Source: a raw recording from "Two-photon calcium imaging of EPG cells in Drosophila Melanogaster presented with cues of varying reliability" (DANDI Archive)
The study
The authors image EPG neurons, the head-direction (compass) cells of the Drosophila central complex, in head-fixed flies walking on an air-supported ball, with a visual stripe and/or wind as direction cues. They ask how cue reliability shapes the head-direction signal, and how cues are combined and learned.

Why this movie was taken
It is one of many recordings, not chosen for what it shows. A bright stripe rotates around an adult female (fly 64, 60D05/GCaMP7f) in open loop, independent of her turns; its speed, direction and position are not in the file. GCaMP7f brightens with calcium, a proxy for activity. The protocerebral bridge runs across the frame; each half maps the full circle of directions. Top: fluorescence, mean of 12 planes. Bottom: same view, rise above each pixel's 20th percentile in the clip; leftover brain movement also shows there. 138 frames, 0 to 29.88 s, about 0.22 s apart, two volumes averaged per frame; motion-corrected in plane, smoothed, rotated 90 degrees, possibly mirrored. Scale not recorded. Ball heading (cumulative degrees): near 0 until 5 s, 100 at 9 s, down to -181 at 19 s, then almost constant to 27 s, the last value.

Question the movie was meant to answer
Where along the bridge is EPG activity, and does it change over time while the stripe rotates and the fly turns or stands still?

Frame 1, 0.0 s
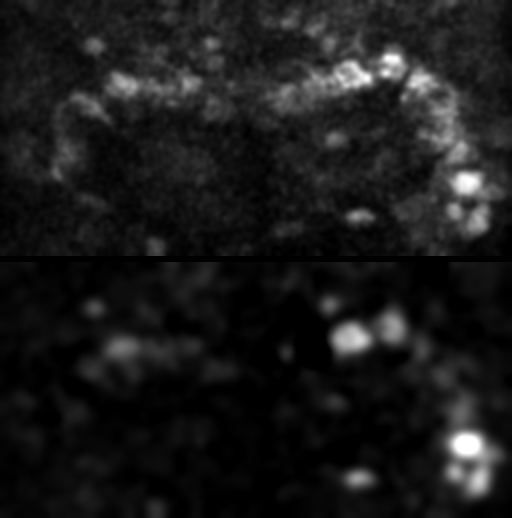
EPG neurons are the fly's compass: each has dendrites in one wedge of the ellipsoid body and sends its axon to one glomerulus of the protocerebral bridge, the arch seen here. In other work, recurrent excitation and broad inhibition, including from Delta7 neurons in the bridge, confine activity to a bump, which appears once in each half. PEN neurons shift it when the fly turns, while ring neurons, through plastic inhibitory synapses, tie it to visual cues. A stripe rotating independently of her turns therefore sets vision against self-motion: the bump may follow either, or compromise.

At the start the fly is hardly turning, yet the compass is active. In the brighter half, GCaMP7f calcium is raised in two neighbouring glomeruli partway along the arm, with the adjacent medial stretch near its baseline; in the other half, a weaker rise sits partway along its arm, plausibly the partner bump. The halves' unequal brightness could reflect expression or depth rather than activity. The strongest signal, a compact round body with smaller ones beside it, lies beyond the last glomerulus of the brighter arm, so it is probably EPG cell bodies rather than part of the compass map. One frame cannot show whether the bump is moving, or what drives it.

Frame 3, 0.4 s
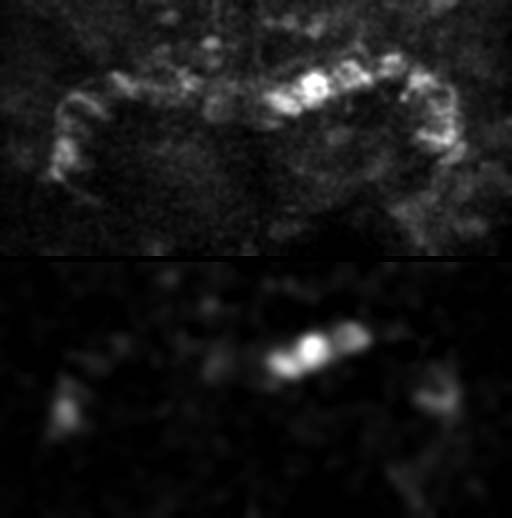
The compass bump is moving while the fly herself hardly turns. In the brighter half, the calcium peak passes to the next glomerulus toward the midline, mostly after 0.2 s, and the glomerulus medial to that also rises; the former peak is dimmer but still lit, perhaps partly because GCaMP7f decays slowly. In the other half, the mid-arm rise fades as the outer end brightens. Both peaks thus travel the same way along the bridge, as expected if the two halves map the circle in the same order. The weak rise at the brighter half's outer end may be the bump wrapping round.

One glomerulus is about 45 degrees. With little turning, the rotating stripe, acting through ring neurons, is a likely driver, but a spontaneous shift is possible.

The compact bodies beyond the arm have gone within 0.2 s, too fast for calcium decay. The same bodies appear in only the opening frame of another recording of this fly, so the first scan probably sampled a slightly different depth; they are not part of the compass response.

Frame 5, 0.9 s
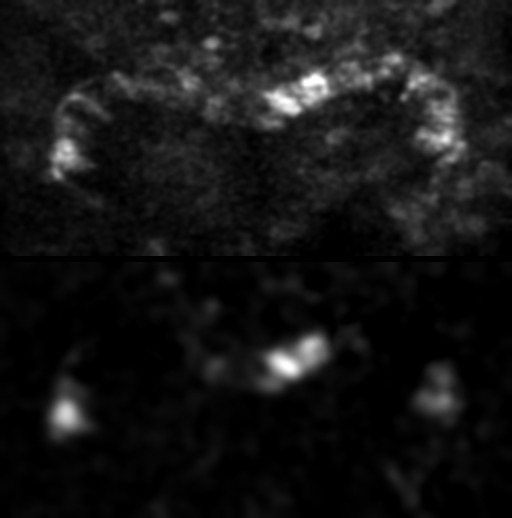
The compass bump steps on by about one more glomerulus while the fly still hardly turns. In the brighter half, calcium in the more medial of the two bright glomeruli overtakes its neighbour, mostly by 0.7 s, and by 0.9 s a faint rise appears still closer to the midline. The glomerulus on the trailing side falls to near baseline, so its EPG neurons have probably stopped firing, silenced as broad inhibition outweighs their fading excitation. The partner peak at the other half's outer end strengthens in place, consistent with the two copies moving together.

The brighter half's outer end also rises, after a dip at 0.7 s. That fits the circular map, in which a bump leaving the medial end reappears laterally, but brain movement could contribute.

A second step in the same direction makes a random jump less likely and steady drive from the rotating stripe more plausible, though the stripe's position is unknown. The peak shifts little after 0.7 s, so its speed is uneven or blurred by glomerular spacing.

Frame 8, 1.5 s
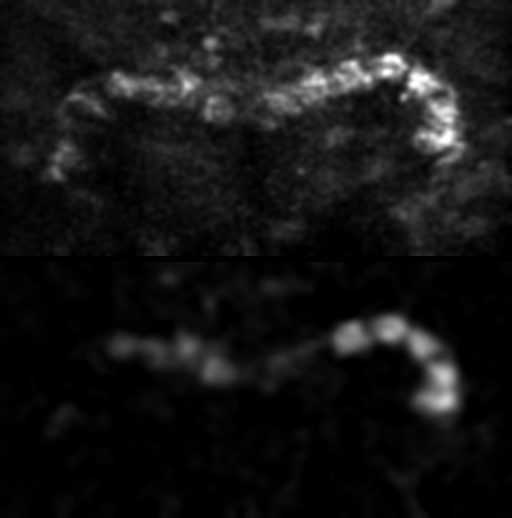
The compass bump is wrapping round the bridge, and it broadens as it does so, while the fly barely turns. In the brighter half, the outer end strengthens by 1.1 s, as expected of a bump that leaves the medial end and re-enters laterally, because the arm's two ends map neighbouring directions. The glomerulus just behind the old peak also relights, against the earlier direction. The medial pair then fades to near baseline by 1.5 s as the gap between these two sites fills, leaving five adjacent glomeruli active. The other half agrees: its outer end fades while its medial stretch rises. This matched exchange argues against brain movement.

The peaks are lower and wider than at 0.9 s, so EPG activity is briefly shared among more directions, which need not mean a less certain heading. Inhibition may be holding the bump less tightly while visual input recruits EPG neurons ahead of it. Slow GCaMP7f decay and frame averaging could add some width, although the relit glomerulus needs new activity. The re-entry fits continued drive from the stripe; the two-sided spread shows only that the bump does not slide smoothly through every glomerulus.

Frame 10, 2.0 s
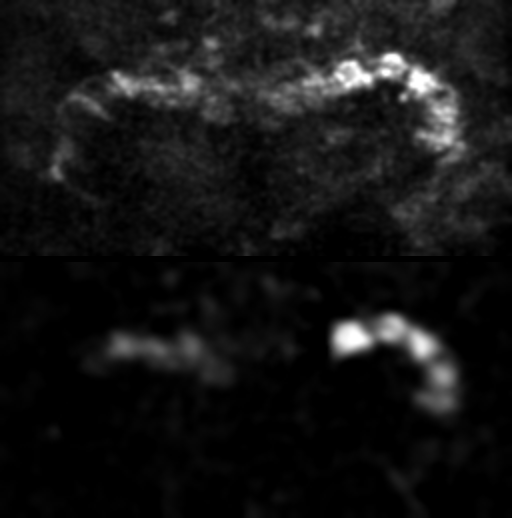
The compass activity is shifting in its original direction, toward the midline in the brighter half, while the fly still hardly turns. There, calcium falls in the two outermost glomeruli and rises in the inner ones. The three innermost of the five lit glomeruli brighten most by 1.7 s, and the innermost becomes the peak by 2.0 s. In the other half, the most medial glomerulus fades and the remaining weight lies farther out, the matching direction along the bridge.

The bump is thus probably tightening around a new direction, as recurrent excitation favours the leading EPG neurons and inhibition suppresses those behind. It is not yet compact: all five glomeruli remain above baseline, and the third forms a second, weaker peak. The rise of the innermost glomerulus in place could also mean that one of two competing directions is winning.

The inward travel after the wrap is what a bump carried steadily round the circle would show, so it adds some support for drive from the rotating stripe.

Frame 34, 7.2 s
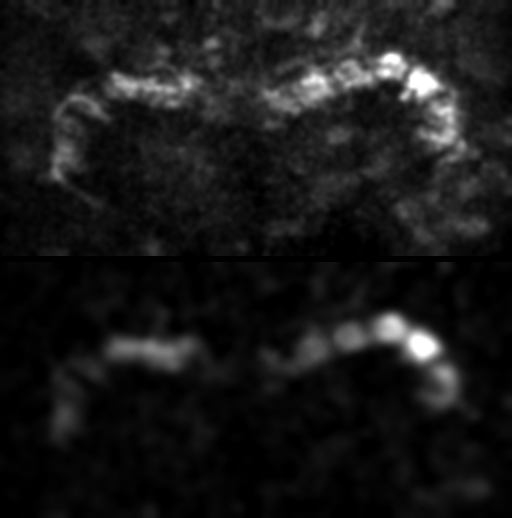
The compass bump has just completed about one full circle of the bridge in roughly 1.8 s, and it has been circling at about this pace since 2.0 s, including nearly two circles while the fly hardly turned. In those earlier circles activity lingered on the brighter half's outer end (3.1 to 3.7 s); now more of it falls on the mid-arm and medial glomeruli. In the latest circle, the calcium peak passes from the outer end toward the midline between 5.2 and 6.1 s, tightens onto the medial pair at 6.5 s and dwells there until 6.8 s. The outer end relights by 7.0 s, and by 7.2 s the peak is on the third glomerulus inward, as at 5.5 s. The other half's peak moves outward to its lateral end, then reappears in its middle and medial stretch.

The fly now turns, but only about 100 degrees from 5 to 9 s, so PEN input tracking her turning would probably move the bump far less. The rotating stripe, acting through ring neurons, is the likelier driver.

The bump briefly weakens and spreads at 7.0 s, straddling the arm's two ends, which map neighbouring directions, with some activity already on the mid-arm. The transfer is faster than the inward sweep, so it probably combines a shift with a partial jump; slow indicator decay adds to the overlap.

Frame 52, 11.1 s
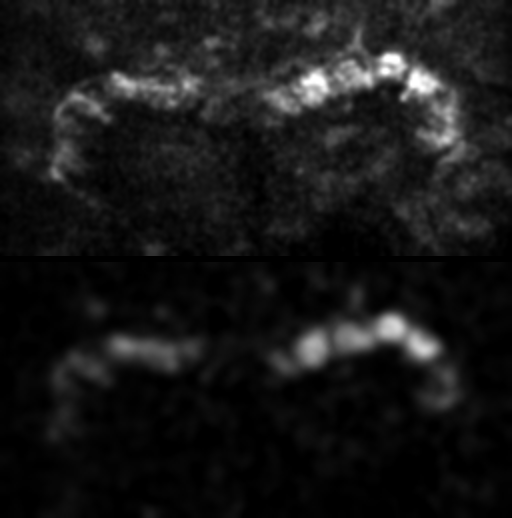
The compass bump circles about twice more, although its second wrap is hard to follow. In the brighter half, the peak reaches the medial pair by 8.1 s, and by 8.9 s the outer end and mid-arm relight together. Calcium then sharpens onto the third to fifth bright glomeruli from the midline by 9.4 s, holds on the third and fourth until 9.8 s, and moves to the medial pair by 10.5 s. The other half matches, its activity passing from mid-arm to the outer end at 8.5 s and again at 10.5 s.

Both medial and more lateral EPG neurons are active at 10.7 s. Weight then returns outward through the third glomerulus to the fourth and fifth by 11.1 s, with only a faint outermost rise, while the other half's peak returns to its mid-arm. Seen alone, this could be a reversal, but the final profile resembles the wrap at 7.2 s and comes about two circle times after it, so a quick, weak wrap is likelier.

The fly's net turning reverses near 9 s and averages about 40 degrees per second to 11 s, yet the bump keeps its pace of about 1.9 s per circle. PEN input may now be opposing or assisting the visual drive, but neither effect is evident.

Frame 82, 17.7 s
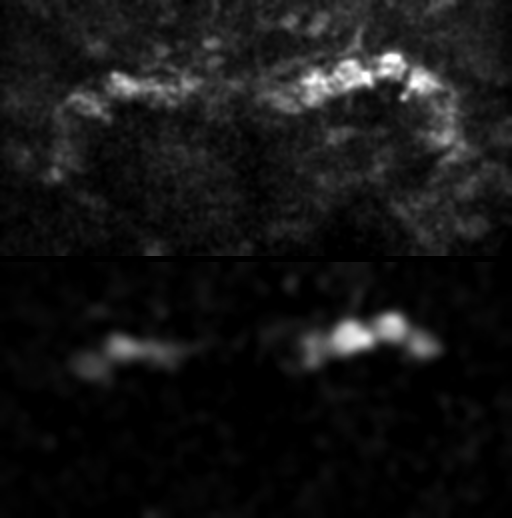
The compass is still circling the bridge in the same direction, with another full circle from 15.7 to 17.7 s, though the fly's net turning has reversed since the earlier circle. Bump direction therefore does not follow her turns. At roughly 180 degrees per second, against her average of 28, this strengthens the case for stripe input through ring neurons outweighing PEN input.

The movement is uneven. In the brighter half, calcium moves from the third glomerulus onto the medial pair and stays there, narrow and strong, from about 16.1 to 16.6 s, with its partner at the other half's outer end. By 17.0 s a weak, broad profile peaks at the fourth and fifth glomeruli; it tightens by 17.2 s and returns to the third. Recurrent excitation may hold the bump until visual drive relocates it, perhaps because the stripe is briefly out of view.

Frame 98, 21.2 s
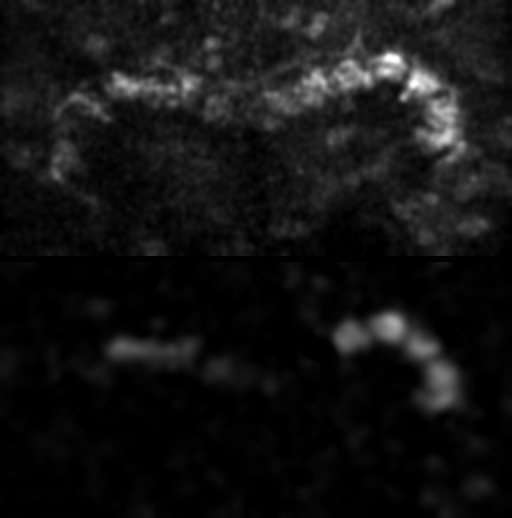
The compass keeps circling although the fly's heading is now almost constant, so net turning, and the PEN input it would engage, is unlikely to explain the movement. From 19.2 to 21.2 s the bump makes one more full circle in the same direction at a similar speed. It did the same while she was nearly still before 5 s, so the circling survives the end of her turning, which again points to stripe drive through ring neurons.

In the brighter half, calcium on the third to fifth glomeruli spreads inward at 19.6 s, and the medial pair takes over by 19.8 s. After a pause there, the outer end joins by 20.5 s, and the fourth glomerulus leads again by 21.2 s, in a weaker, broader profile. The other half's activity moves outward, then returns to its middle and medial stretch. The medial pause recurs despite different ball headings, suggesting a fixed stripe position or an uneven ring network. The wrap shows the arm's two ends, which map neighbouring directions, lit together as one bump straddles them.

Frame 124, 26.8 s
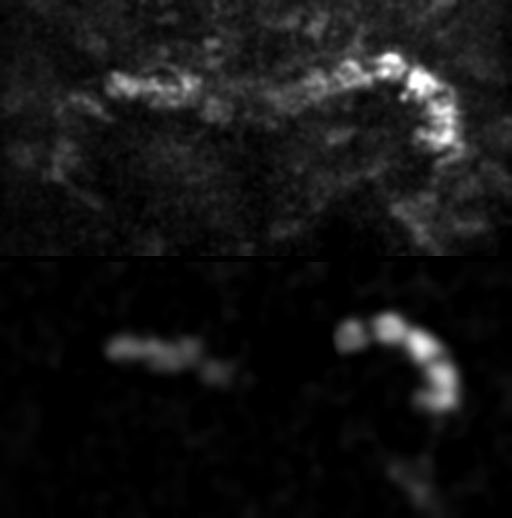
The compass is still circling in the same direction at about the same pace while the fly's heading stays almost constant, so the stripe, acting through ring neurons, remains the likeliest driver. One more circle takes about 1.9 s. In the brighter half, calcium passes from the outer end at 24.9 s to the third and fourth glomeruli at 25.1 s, reaches the medial pair by 25.5 s and lingers to 26.2 s, then reappears across the outer five by 26.4 s. The other half makes the matching circuit.

The bump has weakened: from about 22 to 26.5 s, activity averaged over the bridge is about two-thirds of its level while she was turning between 9 and 19 s. In other work EPG bump amplitude is higher when flies turn faster (PMC9729112), so her stillness may lower the gain without slowing the bump.

The first transfer nearly skips the fifth glomerulus, yet at 26.8 s that glomerulus leads a broad profile. EPG activity thus sometimes jumps and sometimes spreads through intermediate directions, perhaps as inhibition varies in how tightly it confines the bump. The five glomeruli brighten together from 26.4 to 26.8 s, and the other half brightens too, so the final breadth is probably not just fading indicator signal, and a broad bump can be strong. The recovery comes without measured turning, so stillness cannot be the whole explanation.

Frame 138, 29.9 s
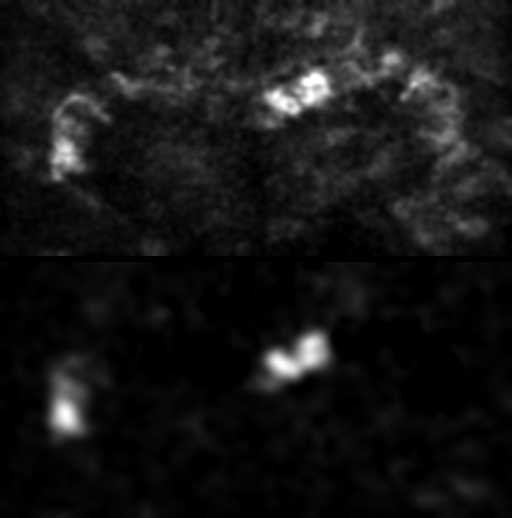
The compass completes another full circle in the same direction, from 27.9 to 29.9 s. In the brighter half, calcium leaves the medial pair, rises weakly at the outer end by 28.1 s and leads on the fifth glomerulus by 28.4 s. The peak then passes in order through the fourth (28.8 s), third (29.2 s) and second (29.4 s), growing narrower and stronger, while the other half's activity moves to its outer end. The wrap is thus fast, weak and diffuse, and the inward sweep slower and orderly, perhaps as recurrent excitation rebuilds a tight bump. Even the stay on the medial pair includes slow inward movement, since the second glomerulus leads until 29.7 s and the first catches up by 29.9 s. These numbers count the bright glomeruli; a dim one lies nearer the midline and lights with this pair.

Across the movie, arrivals at the medial pair fall near multiples of 1.9 s, whatever her turning. That regularity suggests a steadily rotating stripe as pacemaker, though its motion is unrecorded and her heading after 27 s is unknown.

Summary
EPG neurons hold heading as a bump of activity, repeated in each half of the protocerebral bridge. In other work, recurrent excitation and inhibition keep it compact, PEN neurons shift it with turning, and ring neurons tie it to visual cues.

Here the bump circled throughout the movie. In the brighter half, GCaMP7f activity swept from the outer end toward the midline, tightened on the medial pair, then reappeared across the outer glomeruli; the other half made the matching circuit. Activity near the medial pair rose 16 times, about 1.9 s apart, from 0.2 to 29.2 s. That is roughly 186 degrees per second in one direction, whether she was nearly still (before 5 s), turning one way (5–9 s), turning back (9–19 s) or still again (19–27 s). Arrivals stayed within about 35 degrees of a steady schedule while ball heading ranged over 283 degrees, so her turning cannot account for about 15 circles. A steadily rotating stripe acting through ring neurons is the likeliest driver, but its position is not recorded. Other rotating-stripe recordings support this: in two other flies the bump also circled about every 1.9 s, whereas other recordings showed about 6 s per circle or, in this same fly, about 17 s in the opposite direction. The pace is therefore not a fixed rhythm of the network.

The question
EPG activity visits the whole bridge, with paired peaks at offset sites in the two halves. At 29.9 s it occupies the brighter half's medial pair and the other half's outer end; at 1.5 and 21.2 s it covers the brighter half's outer five glomeruli and the other half's middle and medial stretch; at 7.2 s it peaks on the third glomerulus in from the outer end.

The movie answers clearly where activity is and that it changes, with regular recurrence through turning and stillness. It answers only partly why: the bump does not follow net turning, but locking to the stripe cannot be tested directly here. Heading after 27 s is unknown.

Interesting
1. Bump strength varies while its speed does not. Whole-bridge activity at 22–26.5 s, when she is still, is about two-thirds of that at 9–19 s, when she turns, but it is not low during the first still period, and it recovers by 26.8 s without measured turning. In another fly, still until about 22 s, the bump brightened several-fold when turning began while its circling period stayed at 1.9 s. Behavioural state may scale EPG gain; in other work bump amplitude rises with rotational speed (PMC9729112). Confidence is moderate. Test by comparing whole-bridge amplitude with turning and forward speed over many trials.

2. The bump lingers medially and crosses the brighter half's outer end unevenly: the two outermost glomeruli carry about 44% of that half's activity at 2–5 s, 5–8% at 9–20 s and a third at 20–26.5 s. They are thus engaged more when she is still. Visual drive may vary around the circle through uneven ring-neuron synapses or a hidden stripe, and self-motion may change the balance. The difference is clear, its cause uncertain; uneven expression cannot explain a change over time. Test by logging stripe position, shifting its starting angle, and repeating in darkness.

3. The bump sometimes sweeps in order and sometimes nearly skips glomeruli (24.9–25.1 s). The network may switch between sliding and jumping, depending on inhibition. Confidence is low, given frame averaging and indicator decay. Test with faster imaging, varied stripe speeds and Delta7 silencing.

